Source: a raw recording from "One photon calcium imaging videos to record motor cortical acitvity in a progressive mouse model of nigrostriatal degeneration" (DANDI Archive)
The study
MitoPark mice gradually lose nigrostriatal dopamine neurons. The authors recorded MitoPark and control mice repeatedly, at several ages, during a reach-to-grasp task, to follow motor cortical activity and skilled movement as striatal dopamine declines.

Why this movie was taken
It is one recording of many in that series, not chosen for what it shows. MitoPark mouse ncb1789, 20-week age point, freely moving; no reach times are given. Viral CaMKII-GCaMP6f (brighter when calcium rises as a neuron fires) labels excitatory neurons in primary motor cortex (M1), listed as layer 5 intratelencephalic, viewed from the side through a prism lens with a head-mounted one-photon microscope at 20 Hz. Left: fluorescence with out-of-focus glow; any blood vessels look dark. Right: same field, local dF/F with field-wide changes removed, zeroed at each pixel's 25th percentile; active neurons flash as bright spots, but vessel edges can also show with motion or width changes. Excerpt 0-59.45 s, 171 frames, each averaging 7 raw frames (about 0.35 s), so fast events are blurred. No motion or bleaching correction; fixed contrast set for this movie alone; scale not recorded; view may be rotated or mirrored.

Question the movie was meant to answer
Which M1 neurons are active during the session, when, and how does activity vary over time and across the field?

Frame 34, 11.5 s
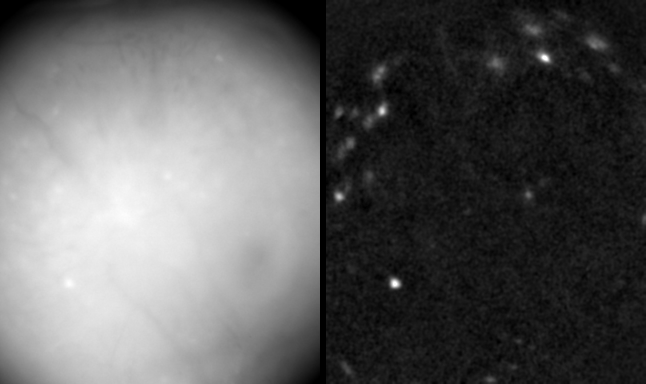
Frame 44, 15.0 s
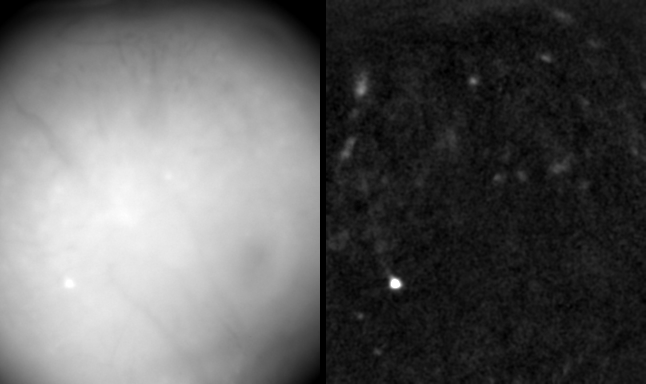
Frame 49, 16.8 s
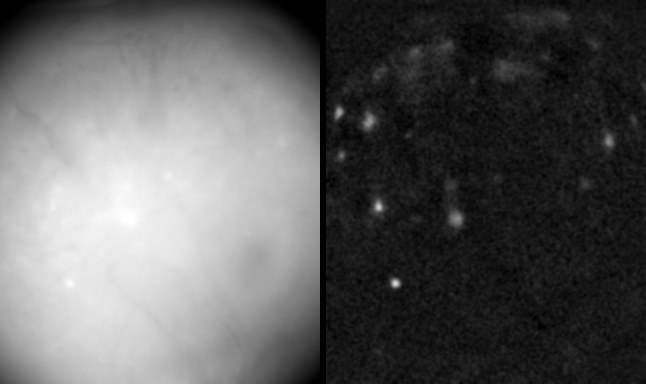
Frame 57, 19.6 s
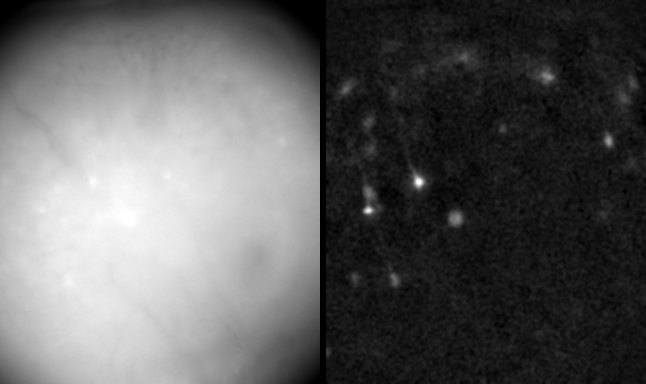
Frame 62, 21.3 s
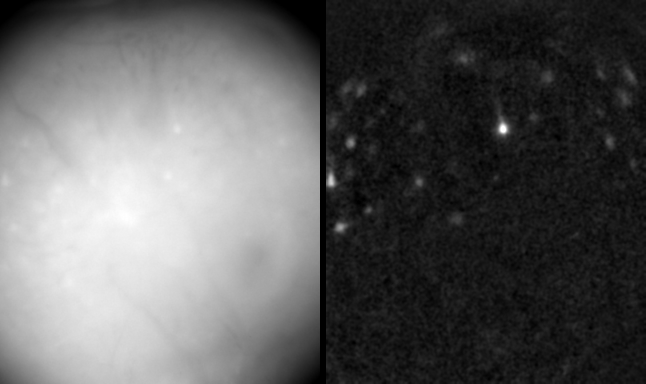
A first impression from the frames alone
Two recurrent leader neurons seem to fall below their own baseline between bouts, so their normal state may be low-rate firing interrupted by pauses. Seen: compact, roughly soma-sized dark spots appear in dF/F at or within a few pixels of the places where these two cells flash at other times. They stand out from the surrounding noise, and the notes read only the bright phases. Known from the background: zero is each pixel's 25th percentile, so a clearly negative soma is dimmer than its usual low level. Inference: these cells may carry tonic calcium most of the time, so a real pause or inhibition shows as a dark soma. If so, pauses are also coded here, and leadership reflects sustained excitability more than isolated bursts. Bleaching alone fits poorly, because the first cell is dark early and bright again later. Surround subtraction, the nearby vessel or a small shift of a bright cell could mimic it.

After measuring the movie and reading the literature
Dark neurons are most likely resting, not pausing
Two busy motor-cortex neurons really do look dark at times, most likely because the movie's zero level was set from a minute in which they were mostly active, so that ordinary rest shows as a dark spot; brief true pauses could not be tested.

Untested first: without spikes, 20 Hz frames or reach times, a true brief pause could not be tested, and the pause test used here is weak. What can be said concerns the dark look of two sites in one movie.

Both sites, 2 of 2, are truly dark at times. Cell A dims at the place and size of its own flash, and so does the right-hand cell of a close pair above it, B2, in raw fluorescence. The dips exceed those of 150 inactive places. The 2.4 s flash peaks between the two cells of the pair, so leader and dark cell may differ.

The best reading is rest seen from a raised zero, about 85% likely. Each pixel is zeroed at its 25th percentile in this 60 s excerpt. In cells active most of the time, that level lies on calcium tails. A has a long flat floor, reached by decay. The preferred levels of A, B1 and B2 lie at 0.03, 0.11 and 0.15 of their ranges, and 0 of 98 cells here prefer the upper half. A constant floor plus positive transients plus real background noise predicts the depth in A (0.16 against 0.18) and B2 (0.47 against 0.46), though the model was fitted to the same traces. A lower zero nearly abolishes the two dark spots.

Several results go the other way. The deepest excursions of B1 and B2 below their floors lie in the lowest 3-4% of surrogates, B2's outside the claimed times; 18 of 98 cells here and 49 of 453 in all six movies exceed every surrogate, more than the roughly 6% due to chance. A's later troughs stay above its early floor. A 5th-percentile zero still leaves 16 of 98 cells unusually dark, against 39 at the 25th. The link between depth and activity is weaker with a separate activity measure (Spearman 0.24-0.53 over six movies, one not significant). A stable bright spot without activity varies by as much as A's dip and follows shift slightly. Low-rate firing in B2 thus remains open, at about 8%.

A lifted 25th percentile is seen in 177 of 453 cells, in MitoPark and control mice alike, so nothing here points to disease. That was counted for display depth only; the cause was examined in detail only in A and the B pair.

The nearest paper opened, PMC8032960, shows that baseline choice changes calcium results; PMC4451462 shows real movement suppression in M1 layer 5. The source preprint, read in passages, has grasp-locked down-modulated cells but not these dips. What is left is a caution: in such displays, a dark soma may simply be a busy cell at rest.

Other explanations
1. Tonic low-rate firing with true pauses: about 8% overall. For: real dimming; B2 above its floor 84% of the time; under-floor excursions of B1 and B2 in the lowest 3-4% of surrogates; unequal troughs in A. Against: low preferred level in A, B1 and B2, flat floor and decay-shaped entry in A. The needed test is weak: added 2 s pauses of 0.3% and 0.5% gave -0.28 and -0.36 against -0.20 without, and a 1% pause was partly absorbed as a lower floor. Tests that cannot be run here: spikes, 20 Hz frames, reach times.

2. Surround subtraction or bright neighbours: under 5%. Dark in raw fluorescence and against inactive pixels; correlation with bright cell C in quiet frames 0.13 (A), -0.13 (B2). Only C was tested as neighbour.

3. Motion or vessel: under 5%. Shifts at most 0.54 px; quiet-frame correlations with shift -0.23 to 0.16 for A and B2. The vessel is elsewhere. A stable bright spot without activity, G, correlates -0.32 with shift and varies by about 0.2-0.3%, as much as A's dip, so small dips alone could come from tissue or focus shifts. Focus was not measured.

4. Bleaching: does not fit A, dark early and bright later.

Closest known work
Nearest: PMC8032960 (opened in passages). It compares baseline (F0) choices and shows that they change event results, in some cases to negative mean amplitudes, for which the authors suggest uncorrected bleaching. Same: baseline choice sets sign and size. Differs: no 25th-percentile pixel zero, no dark busy somata. Left as new: only this particular illustration.

PMC13252005 (opened in passages): same project; grasp-locked down-modulated M1 cells. Differs: no between-bout dips.

PMC4451462 (opened in passages): patch recordings, M1 layer 5B cells with basal firing of 5.7 Hz and movement-suppressed cells (17 of 45). Same: real suppression exists in M1 layer 5. Differs: spikes, known movement state, no MitoPark.

PMC5871355 (CNMF-E; opening only): method for one-photon background.

PMC10601372 (layer 5 IT cells in skilled movement; opening only): same cell class, no pauses mentioned there.

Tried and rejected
Rejected as main cause: surround subtraction, neighbour C, in-plane motion, vessel, bleaching.

Not supported: tonic firing with pauses as the main state.

Weak or partly failed tests: the pause test is insensitive to short or small pauses; the surrogate test is fitted to the trace it judges, and 49 of 453 cells exceed it below the floor; zeroing at the 5th percentile does not remove every dark cell (16 of 98 left); the depth-activity correlation of a check is partly built in and is weaker with a separate activity measure.

Other limits: a check merged B1 and B2, so its depth 0.50, duty 0.67 and mode 0.21 are for the merged site; a check treats them apart. Frames 8 and 50.7 s gave nan in a check and were redone in a check. Cells were not matched between movies. Focus and reach times were not testable.

Processing: the 25th-percentile zero, computed within this 60 s excerpt, can by itself make the dark spots, and another excerpt would give another zero. Averaging 7 frames hides short pauses. Local blur subtraction leaves faint rings, but the dimming itself is in the raw panel.

